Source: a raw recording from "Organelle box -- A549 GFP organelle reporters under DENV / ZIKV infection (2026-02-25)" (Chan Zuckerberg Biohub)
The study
Live A549 human lung adenocarcinoma cells, each well carrying one GFP-tagged organelle marker (EDC4, MAP1LC3B, NCLN, ATP1B3 or GOLGA2), were imaged in 3D every 6 h on a spinning-disk confocal in two uninfected wells, a Dengue-infected well and a Zika-infected well. The collection allows organelle markers and label-free cell appearance to be compared with and without infection.

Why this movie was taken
It is one field of an uninfected control well (A4), one of 17 control fields with this marker, for comparison with Dengue (C4) and Zika (D4) fields. Left: GFP-tagged ATP1B3, a plasma membrane marker, as a maximum projection that may not span the whole cell depth, shown with gamma 0.7; the brightest parts can saturate. Right: label-free phase of the same field, one plane. There are 4 frames, at 0, 6, 12 and 18 h after the first; 0.352 µm per pixel. Cells can move, divide or detach unseen between frames. Bleaching, drift and focus are not corrected. Fields were not selected for what they show, and those of one well may overlap.

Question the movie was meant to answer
Without virus, do the ATP1B3-GFP signal and the shape, number and arrangement of the cells change over 18 h, and if so, how?

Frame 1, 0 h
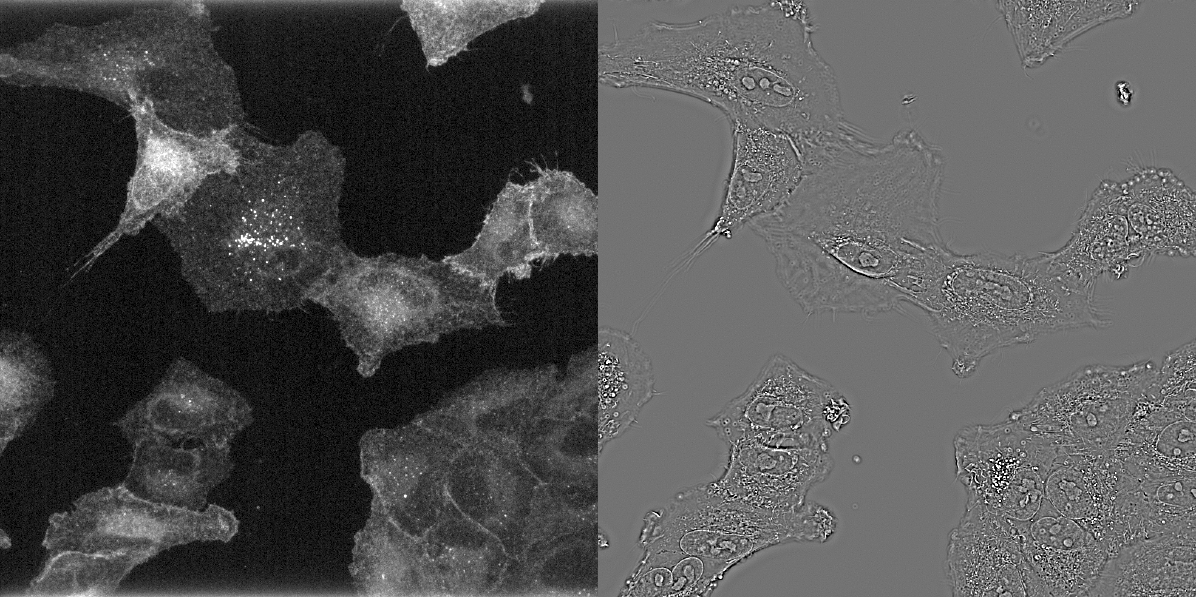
These A549 lung carcinoma cells carry GFP on ATP1B3, the β3 subunit of the Na⁺/K⁺-ATPase. Known from other work, the β subunit pairs with the catalytic α subunit in the ER and escorts it through the Golgi to the plasma membrane, where the pump exports three Na⁺ for two K⁺, sustaining ion gradients and cell volume; endocytosis returns some of it to endosomes and lysosomes. Without virus, this well shows how far growth and migration alone alter the marker and the cells.

The culture is subconfluent: a cohesive island, a loose chain and small groups leave open substrate to spread into. ATP1B3 outlines cell borders and fine protrusions and spreads as haze over the cell bodies, as expected of a surface protein seen in projection. Contacts look brighter partly because two membranes meet there. Cells differ widely in signal: a compact, tapered cell is bright, probably through both thickness and expression, and its trailing fibres suggest recent retraction. Its broad, thin neighbour has a dim surface but a cluster of bright puncta near the nucleus, probably endosomes or lysosomes, though GFP alone cannot identify them. Phase shows spread cells with intact nuclei and prominent nucleoli, and no clear mitotic rounding.

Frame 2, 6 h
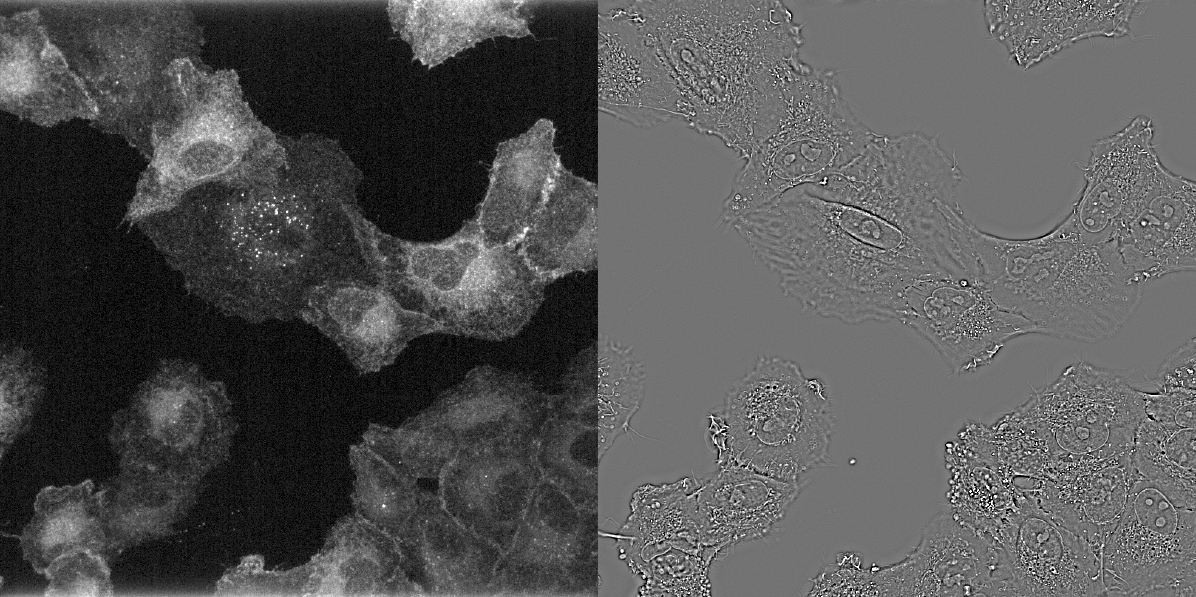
The cells keep crawling and re-spreading without virus, and ATP1B3 follows their changing membranes. The tapered cell has drawn in its long trailing fibres and flattened along its neighbours, supporting the earlier reading of rear retraction. Its central haze is weaker, as expected if thickness contributed to its brightness. The ATP1B3 rim around its nucleus, partly hidden by haze at 0 h, now stands out all the way round, so flattening has probably exposed a standing pool in the ER and nuclear envelope. In other work, β subunits leave the ER only after pairing with α (PMC8192048), so some always wait there.

In the broad, dim cell, the puncta have changed from a tight band beside the nucleus to a looser ring, without clear loss. Microtubule motors probably redistributed these endosomes or lysosomes.

In the chain, two cells, each with its own nucleus, now lie where one large cell with a long nucleus lay at 0 h, while the pair beyond it is still a pair. The large cell probably divided and its daughters re-spread, though a cell moving along the chain is possible; the 6 h gap hides which. Other cells have entered at the edges, and a small opening has appeared between cells in the island, showing that its contacts remodel.

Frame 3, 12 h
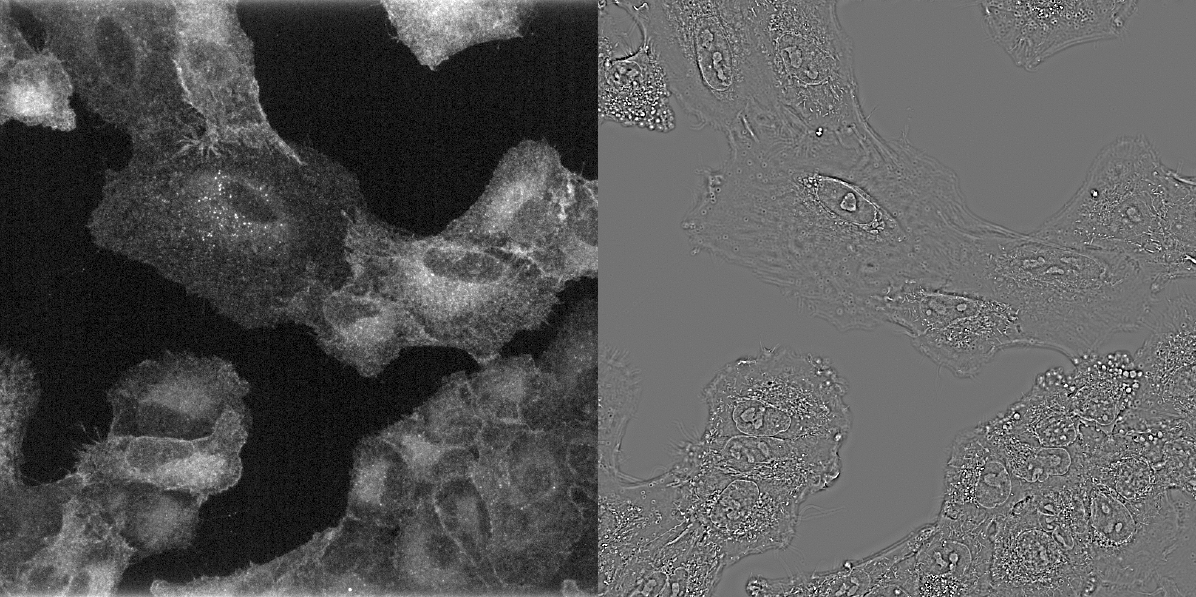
The cells keep migrating over and between one another, and ATP1B3 stays at the surface throughout. The formerly tapered cell has withdrawn from the broad, dim cell and elongated away from it, leaving spiky ATP1B3-positive processes at the junction, probably retraction fibres. The broad cell has spread into open substrate on that side. Its puncta are about as numerous as at 6 h but stand out roughly 40% less from their surroundings, and lie mostly on one side of the nucleus. The diffuse ATP1B3 around them has not dimmed, so bleaching alone is a poor explanation; cargo turnover, acid quenching of GFP or movement out of the projected depth could contribute.

In the small separate group, a brighter cell with a sharp border now separates dimmer neighbours. It probably migrated in from the adjacent cells, though division is possible. The island's opening has closed and its cells look more crowded, suggesting that contacts re-formed.

The chain still holds the two cells seen at 6 h, each with its own nucleus, so the gained cell has persisted. The broader one has spread and flattened, lengthening its nucleus, and its leading edge has made first contact with the island, with a short ATP1B3-rich border at one meeting point. Some island cells beside this contact are rich in vesicles or droplets, without clear fragmentation.

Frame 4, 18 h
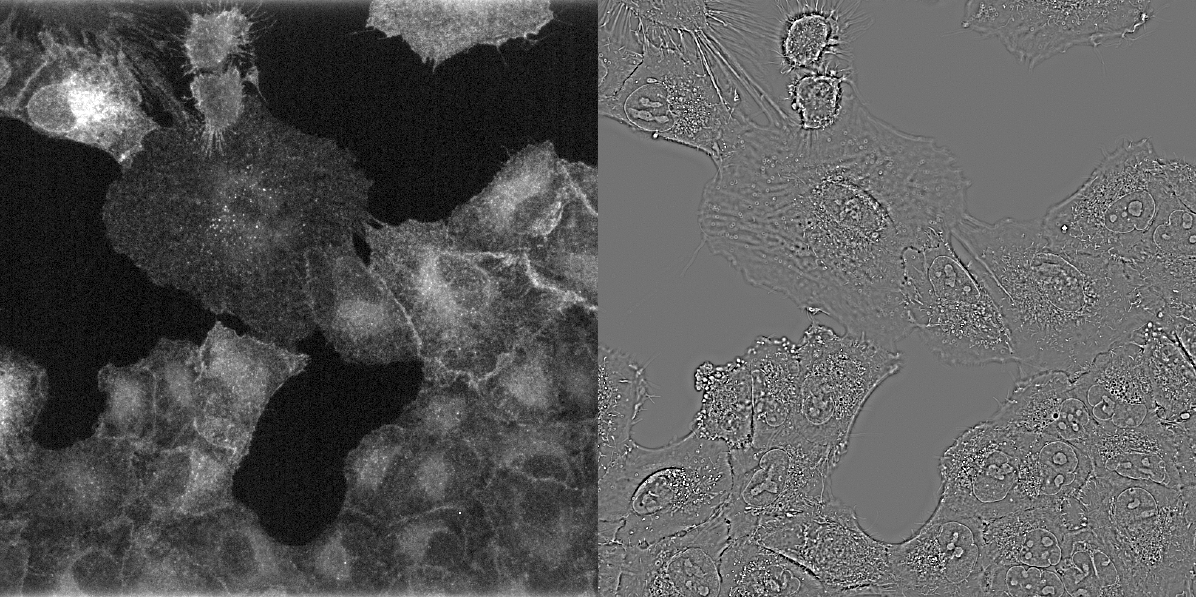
The formerly tapered cell has most likely divided. Two rounded cells of similar size, each about 20 µm across, now sit side by side where it lay, and ATP1B3 covers both surfaces and the spiky fibres anchoring them to the substrate. This fits daughters soon after cytokinesis, before re-spreading; mitosis itself fell within the gap. Two separately rounded cells remain possible, but neither shows obvious fragmentation.

Beside them, the dim neighbour has pulled back, leaving long parallel fibres, and a bright, spread cell occupies the edge, probably the compact one seen there earlier. Its ATP1B3 outlines the nucleus and concentrates on one side, probably newly made protein in the ER and Golgi, though endosomes could contribute.

The broad cell keeps scattered puncta in similar number, about as faint as at 12 h, so this pool persists for 18 h without virus. The small separate group has joined the island and reached or nearly reached the broad cell. The chain's first touch on the island has widened into a long, continuous ATP1B3-lined border, and its two cells now share a straight border of their own. Migration, spreading and probably proliferation are filling the open substrate, with ATP1B3 still at the surface.

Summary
A549 cells deliver ATP1B3, the Na⁺/K⁺-ATPase β3 subunit, through the ER and Golgi to the surface, where known pump activity sustains ion gradients and volume. Endocytosis returns some inward. At 0 h, ATP1B3 marks the borders, protrusions and surface haze of subconfluent cells, and one broad, dim cell holds bright puncta near its nucleus. By 6 h, a tapered cell has retracted its trailing fibres and flattened, the puncta have loosened into a ring, and two cells occupy the place of one in the chain, probably after division. By 12 h, the tapered cell has elongated away from the broad cell, whose dimmer puncta lie mainly on one side of the nucleus. The chain has touched the island, and an opening in the island seen at 6 h has closed. By 18 h, two rounded cells, probably daughters, occupy the tapered cell's place, and a dim neighbour has withdrawn, leaving long fibres. The chain's contact with the island has widened and the small separate group has joined it, leaving a nearly enclosed gap of open substrate. Migration, spreading and probably division drove these changes, with ATP1B3 at the surface throughout.

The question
Partly answered. Without virus, ATP1B3 keeps its surface and border distribution in all four frames. Mean signal over cell-covered area does not fall, but apparent brightness varies between cells and over time as they thin, round or crowd. The broad cell's puncta shift and dim by roughly half from 0 to 18 h, and one edge cell has a strong juxtanuclear pool at 18 h. Cells change shape repeatedly. Cell cover rises from about 51% to 56, 65 and 72% of the field, more cells are present at 18 h than at 0 h, and separate groups merge. I see no widespread rounding or loss; similar rounded pairs appear at 18 h in another uninfected well. Entry cannot be firmly separated from division at 6 h intervals, and bleaching, saturation, focus and projection depth prevent measuring ATP1B3 amount. One field cannot represent the well.

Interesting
1. The broad cell's puncta dim more than they disperse. About 80 to 90 bright puncta are detectable at each time and their spread grows only slightly, but their contrast falls by nearly half, mostly between 6 and 12 h, while the diffuse ATP1B3 around them holds steady. They could be endosomes or lysosomes whose cargo turns over or whose acidity quenches GFP; movement out of the projected depth is also possible. Dimming and rearrangement are fairly certain, identity and cause are not. LAMP1, EEA1 or LysoTracker with minute-scale full-depth imaging and a pH-insensitive tag would test this.

2. Neighbours differ strongly in ATP1B3, and the broad cell combines a dim surface with many puncta at 0 h. Thinness may explain the dimness, but lower expression or greater internalisation is possible. Confidence is low. Full-depth stacks with a membrane dye, surface labelling and a GFP pulse-chase could separate these.

3. ATP1B3 borders at 18 h are brightest within the chain, intermediate where it meets the island and faintest around the broad cell. Relative to the cell bodies beside them, however, these borders stand out by a similar factor, about 1.6 to 2. Border brightness therefore seems to scale with each cell's own signal, and two apposed membranes may suffice. Known β1 subunits support adhesion in other epithelia (PMC8192048), so a β3 contribution remains a guess. Comparing ATP1B3 with a membrane dye and E-cadherin, then depleting ATP1B3, would test this.

